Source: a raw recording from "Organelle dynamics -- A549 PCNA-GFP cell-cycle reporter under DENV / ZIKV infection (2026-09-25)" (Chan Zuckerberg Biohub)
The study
A collection of live 3D recordings of A549 human lung adenocarcinoma cells, endogenously tagged with PCNA-GFP and left uninfected (well C2) or infected at MOI 5 with dengue (C3) or Zika virus (C4), 33 fields each. It was made to follow a cell-cycle reporter during infection, alongside label-free imaging.

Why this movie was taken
It is one field of the Zika well (C4, MOI 5, 70,000 cells seeded), not chosen for what it shows, and may be uneventful. Left: PCNA-GFP fluorescence (white), which marks DNA replication foci in S phase. Right: label-free phase of the same field, one plane. No channel reports which cells are infected. 91 frames, 30 min apart, from 3 to 48 h after infection; virus was added before filming. 0.227 µm per pixel in the original 1194 by 832 pixel movie. The fluorescence is a projection that may not span the full cell depth, reduced in size and shown at gamma 0.55 with fixed contrast; the brightest parts can saturate. Bleaching, drift and focus are uncorrected. Fields of one well may overlap, so they are not independent replicates.

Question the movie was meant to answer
How, if at all, do PCNA signal, cell division, and cell shape and number change over time in a Zika-exposed culture, compared with the uninfected and dengue wells?

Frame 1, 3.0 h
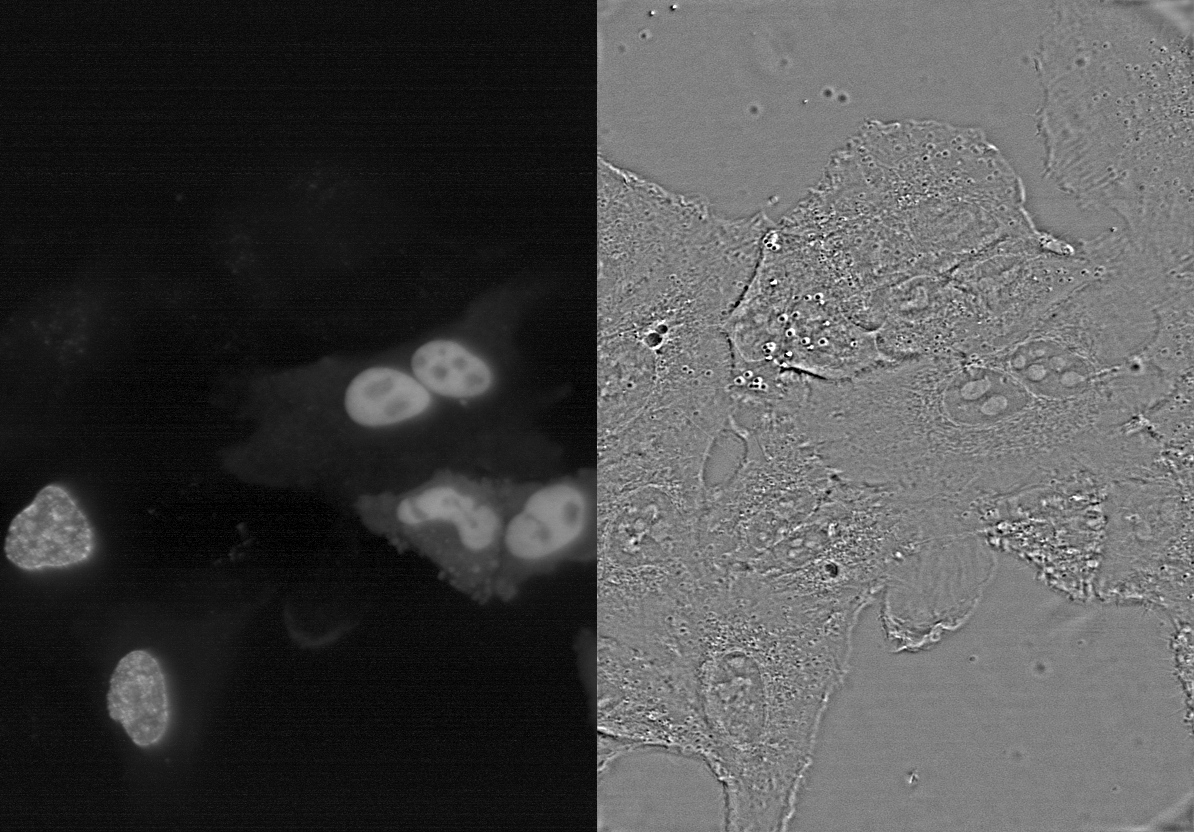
These are A549 lung carcinoma cells, spread as a sparse, patchy sheet with bare substrate beside it. PCNA is the sliding clamp that holds DNA polymerase on its template: it is diffuse in the nucleus in G1 and G2, gathers into foci at replication sites in S phase, and disperses through the cell when the envelope breaks down at mitosis. Zika, a positive-strand RNA virus, replicates in the cytoplasm on remodelled ER, so the experiment asks whether infection disturbs the cell cycle, division, shape or survival. At 3 h, known flavivirus timing places most virus at entry and first translation, and nothing here identifies infected cells.

The cells are out of step with one another. Two nuclei are replicating DNA, their PCNA in many fine foci. Two neighbouring nuclei hold smooth PCNA excluded from nucleoli, fitting G1 or G2; they seem to share one flat cytoplasm, so they may belong to a binucleate cell or to close sisters. Beside them, a lobed, bent nucleus sits in a compact, granular cell with raised cytoplasmic signal, perhaps thicker or stressed. Several other cells have nuclei in phase but almost no PCNA-GFP, so they are either low in PCNA, probably non-cycling, or untagged. None is visibly rounded for mitosis.

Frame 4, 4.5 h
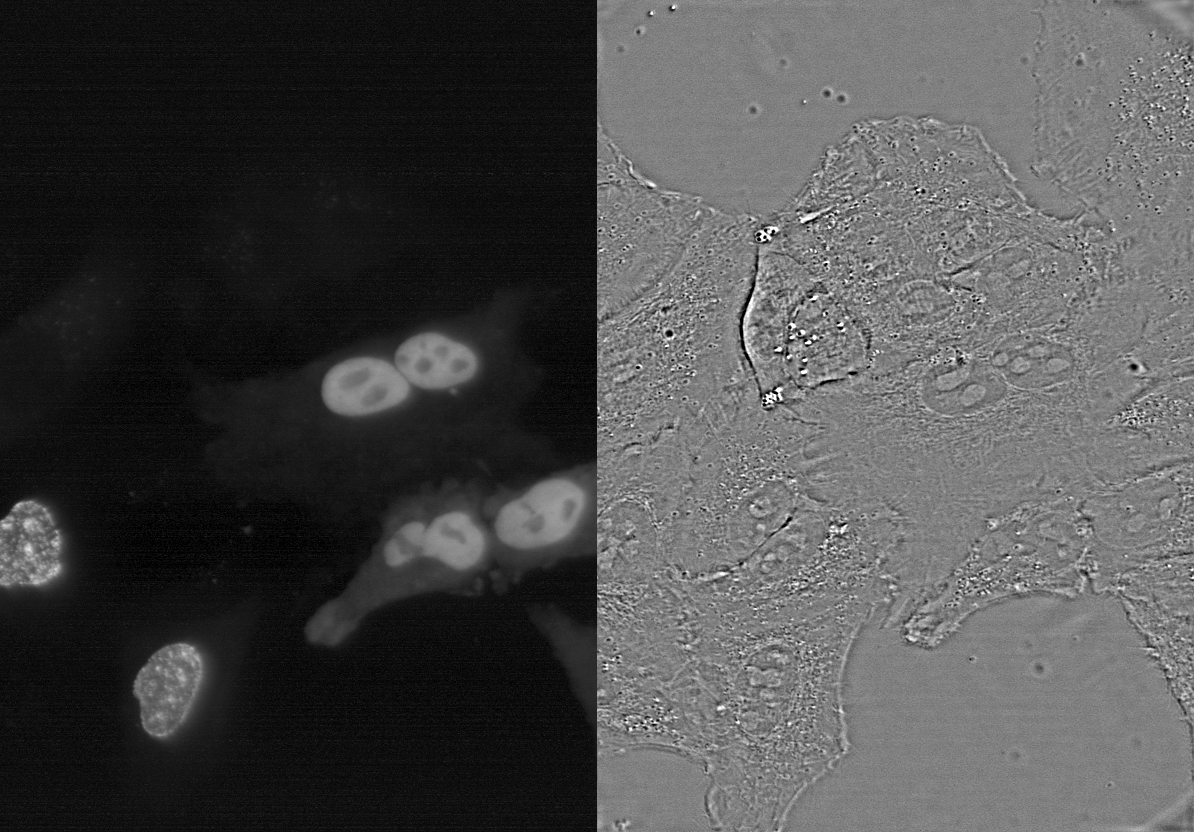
The lobed-nucleus cell has begun to spread and crawl. A short process appears on its side facing the bare substrate by 3.5 h, and by 4.5 h it is a long arm with a blunt tip, probably driven by actin assembly and new adhesions. The cell has also flattened and lost much of its granular look, so my suggestion of stress is weaker. Its nucleus is now pinched into one small and one large lobe. A thin bridge may still join them, and mechanical deformation or an old missegregation could explain the shape. This is not mitosis, since PCNA stays nuclear.

The two replicating nuclei are probably in mid S phase, since PCNA marks the nuclear rim as well as many interior foci. In the one at the field's edge the foci grow coarser and brighter by 4.5 h, as expected when the cell moves on toward late-replicating domains; the other still has many small foci. The smooth pair shifts together within its shared cytoplasm and forms no foci, which favours one binucleate cell. Among the PCNA-poor cells, one margin has tightened into a smooth arc between two anchored corners, probably under actomyosin tension. None of this identifies infection.

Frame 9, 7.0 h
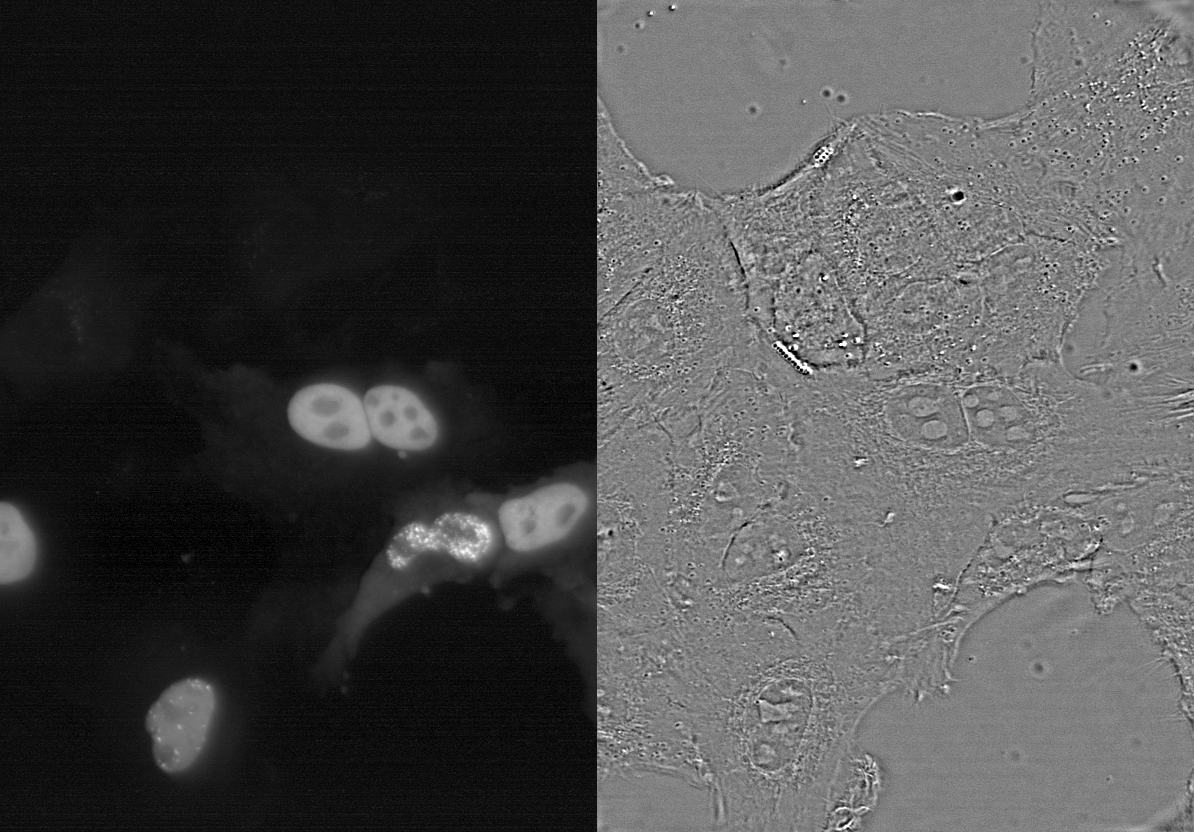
The cell cycle is advancing in three PCNA-bright cells, each at a different point. The replicating nucleus at the field's edge gathers its PCNA into fewer, larger foci by 5.5 h and is smooth by 6.0 h, as expected when clamps unload after late-replicating chromatin is copied and the cell enters G2. The other replicating nucleus follows: by 7.0 h most PCNA is diffuse, leaving a few foci, a late-S pattern.

The lobed nucleus was in G1: between 6.5 and 7.0 h bright foci appear in both lobes together, so they probably share one cytoplasmic CDK signal that fires their origins. Meanwhile its arm thins to a beaded strand, flares into a brief ruffle, then shortens, suggesting protrusion with weak adhesion.

A PCNA-poor cell at the field's edge is probably dividing too. At 5.0 h it is a raised, rounded body on radiating retraction fibres, its weak GFP spread evenly through it, and by 5.5 h flat cells cover the space again. Such rapid rounding and respreading fits mitosis, though the daughters are not resolved.

The smooth pair stays focus-free, its G1 or G2 state unresolved. Replication can start and finish in this Zika-exposed culture, but the infection status of these cells is unknown.

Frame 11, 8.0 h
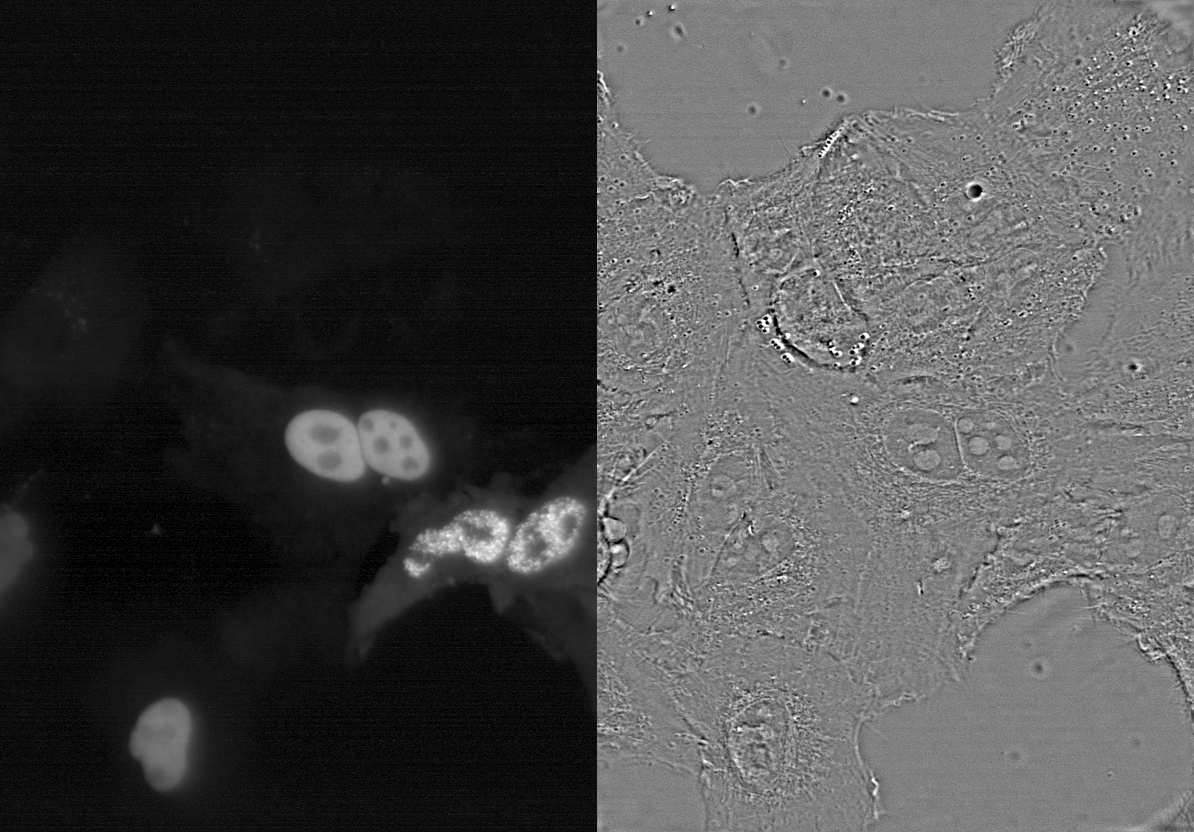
Two touching cells have now crossed from G1 into S phase almost together, so they may be sisters from one earlier division. The lobed nucleus already had foci at 7.0 h. Its neighbour's PCNA was still smooth then, but by 7.5 h it fills with dense foci that spare the nucleoli. Such an abrupt change fits many origins firing as CDK activity rises and clamps load. By 8.0 h both nuclei are densely speckled, an early-S pattern, while the lobed cell's arm has shortened into a broader wedge.

The late-S nucleus lost its last foci by 7.5 h and stays smooth, so it has probably entered G2. At the opposite edge from the new S-phase cells, the cell already in G2 by 6.0 h is probably entering mitosis: at 8.0 h its nuclear PCNA turns dim and blurred beside rounded, refractile lobes. Death with blebbing, or the nucleus leaving the field, remains possible. The smooth pair is unchanged.

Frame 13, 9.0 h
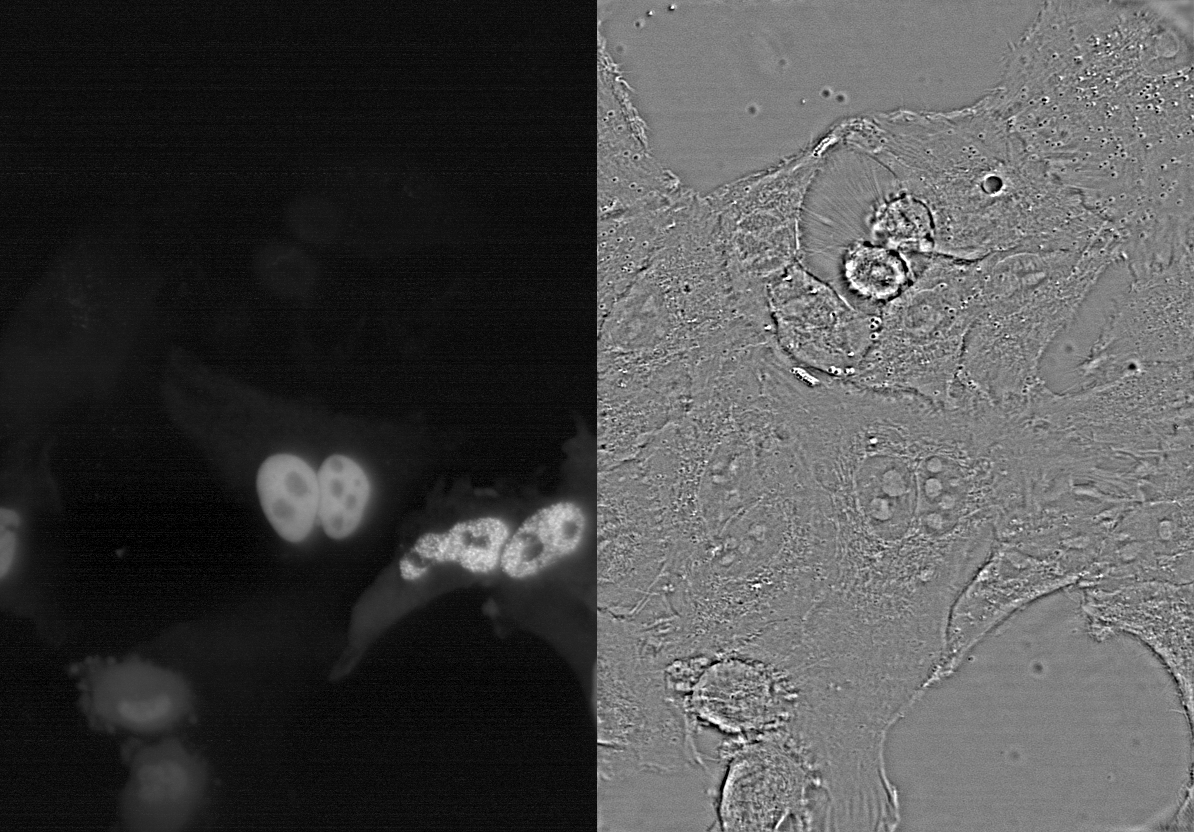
The cell that finished replicating by 7.5 h has now divided. At 8.5 h it is a sphere anchored by retraction fibres, with PCNA-GFP spread evenly through it after envelope breakdown and a faint darker band that is probably the metaphase plate. By 9.0 h two blebbing daughters lie side by side, and a crescent of PCNA in at least one suggests nuclear re-import, as expected in telophase. G2 was therefore at most about 1.5 h, unless a few late foci lingered unseen.

A PCNA-poor cell in the upper sheet draws in its margins at 8.5 h and is replaced by two touching round cells at 9.0 h, leaving bare substrate crossed by fine fibres. This is probably another division, though rounding of two cells or early death is possible. If so, my "probably non-cycling" was wrong for this cell, and weak or absent tagging is likelier.

The edge cell regains a brighter nucleus, favouring mitotic exit over death. The speckled neighbours remain in S phase.

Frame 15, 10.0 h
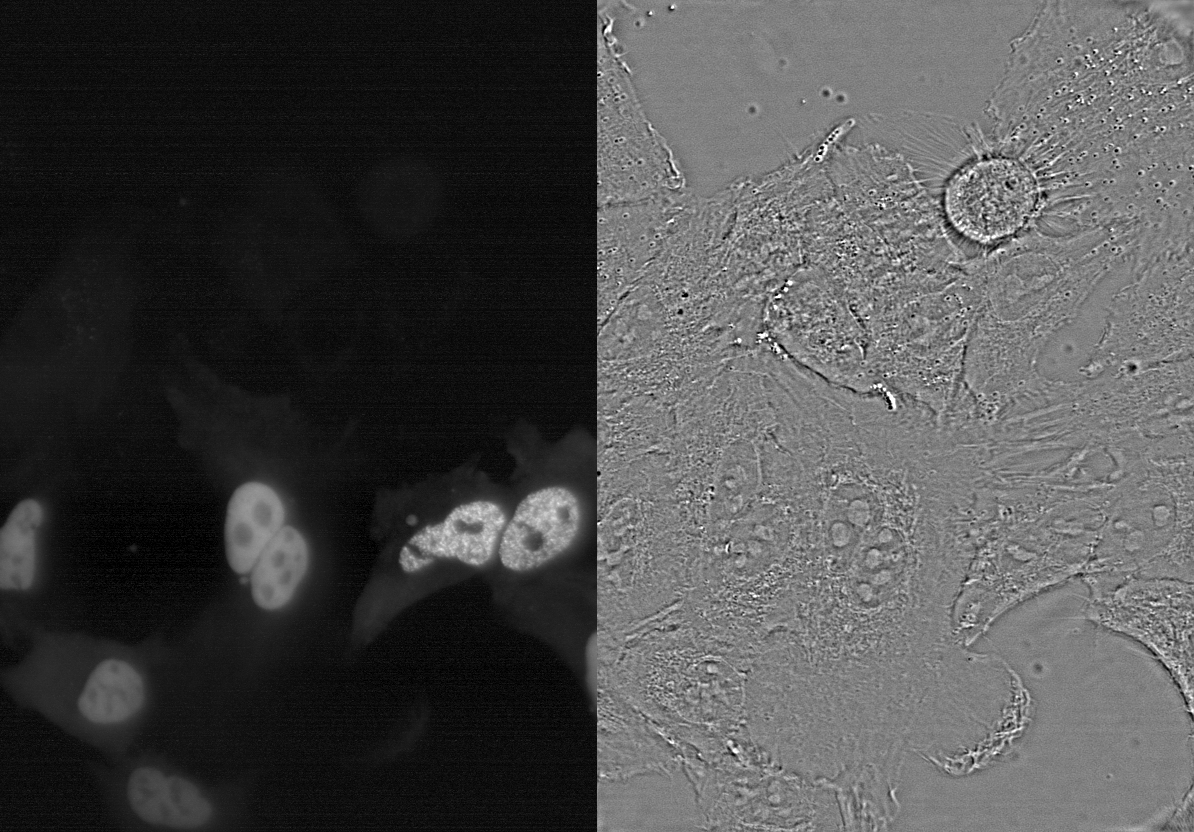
The earlier divisions are finishing and another cell is entering mitosis. The PCNA-bright daughters have rebuilt their nuclei: at 9.5 h PCNA is concentrated again in smooth nuclei, and one daughter has flattened. The other stays rounded until it spreads by 10.0 h. This fits import through a resealed envelope and regrowing adhesions in early G1.

The two PCNA-poor round cells flatten by 9.5 h and cover the bare patch, favouring division over death. A neighbour then draws in its margin and by 10.0 h is a sphere on radiating retraction fibres, its faint GFP spread evenly. It is probably in mitosis, so weak signal does not mean non-cycling here.

The smooth pair slides and turns together while a broad lamella with a ruffled, faintly fluorescent edge advances over bare substrate nearby. It may be the front of that binucleate cell. The two S-phase neighbours keep dense, fine foci, about 3 h after onset, so replication continues. Infection status remains unknown.

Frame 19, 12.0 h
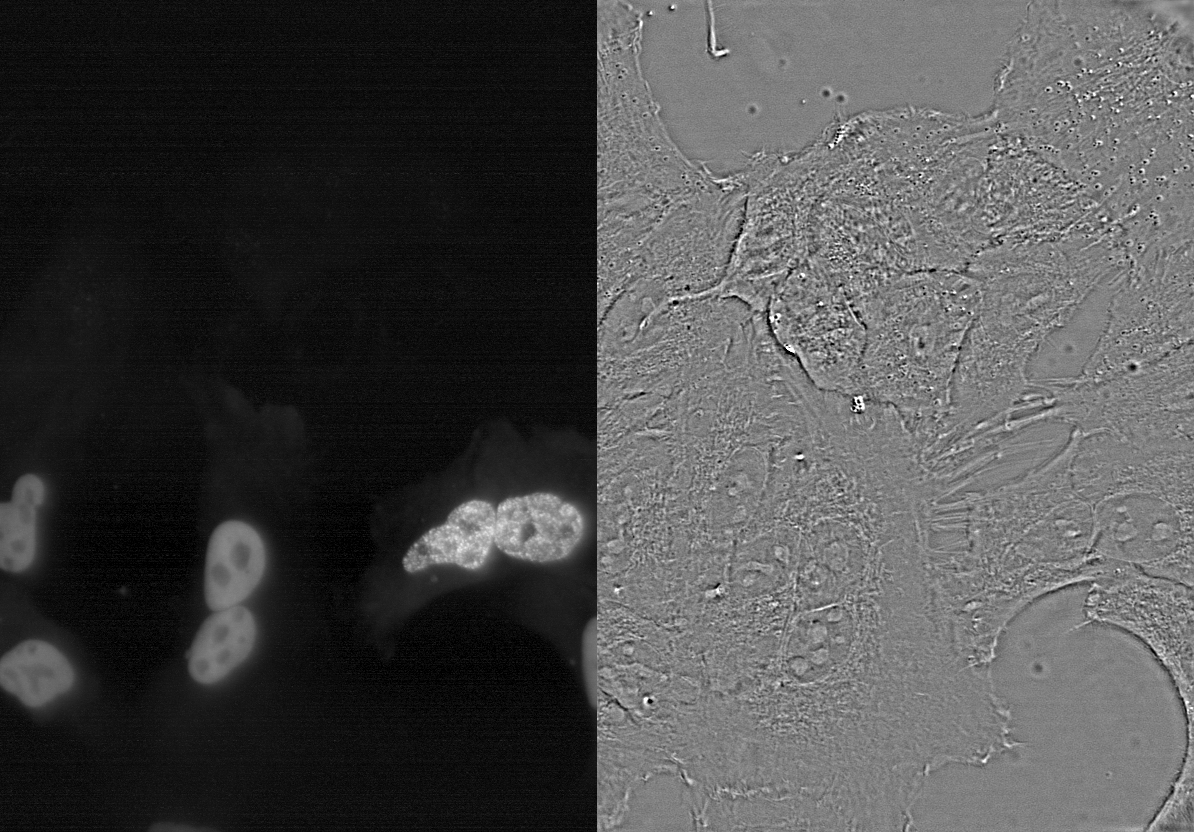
The cell that rounded at 10.0 h has left its rounded state: by 10.5 h it has flattened into the sheet. This favours completed mitosis, though I cannot separate two daughters among its granular neighbours. The earlier PCNA-bright daughter still in view has a larger nucleus with PCNA excluded from irregular nucleoli, consistent with chromatin decondensation and nuclear growth in G1.

The two S-phase neighbours move from fine speckles toward coarser, brighter clusters by 12.0 h, about 5 h after onset, probably early-to-mid S as replication shifts to later domains.

The smooth pair swings from side-by-side to end-to-end without forming foci. Nine hours of diffuse PCNA favours long G1 or arrest over ordinary G2. If binucleate, it may be in a p53-dependent arrest, since A549 retains wild-type p53. A small PCNA-positive bud, possibly a micronucleus, stays beside one nucleus.

The nearby lamella's ruffle collapses by 10.5 h, leaving concave edges between anchored corners, suggesting contractile tension.

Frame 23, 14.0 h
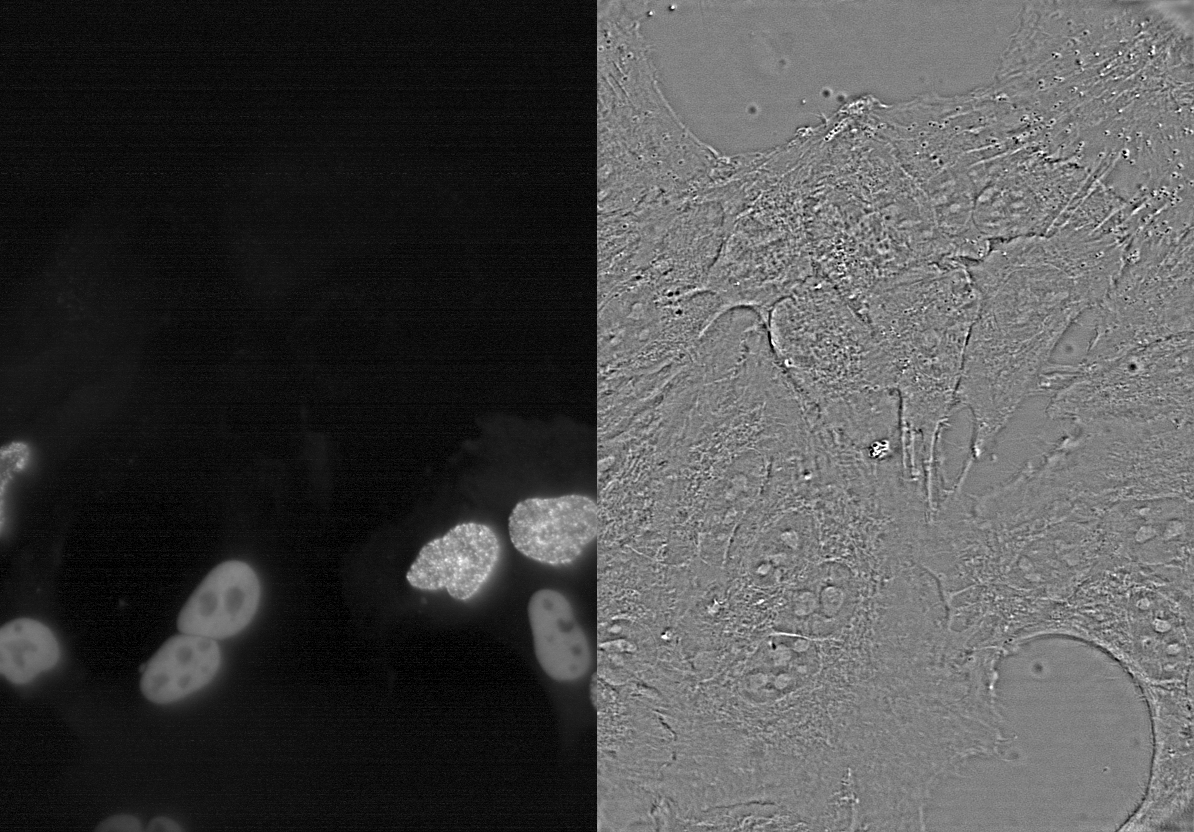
Another cell has started replicating its DNA, while the two S-phase neighbours continue. The bud-bearing nucleus at the edge, next to the G1 daughter, has smooth PCNA through 12.5 h, then dense foci at 13.0 h. Its origins therefore fired within about one frame, and the foci persist at 14.0 h. It is probably a daughter of the edge cell that left mitosis near 9.0 h, which would make its G1 only about 4 to 4.5 h. The G1 daughter beside it stays smooth.

The S-phase neighbours separate but keep their foci about 7 h after onset. Their dark nucleolar gaps become less distinct as signal collects in interior clusters and along the rim, probably mid-S replication of perinucleolar and peripheral chromatin. The texture looks finer than at 12.0 h, so coarsening was not a steady clock. The lobed nucleus draws its narrow lobe in, favouring one deformable nucleus over two bridged ones. Just below the neighbours, a further nucleus with smooth PCNA and clear nucleoli moves into view from the edge, without foci.

The binucleate candidate still forms no foci after 11 h, strengthening long G1 or arrest. The sheet spreads over a bare patch below it. Infection status remains unknown.

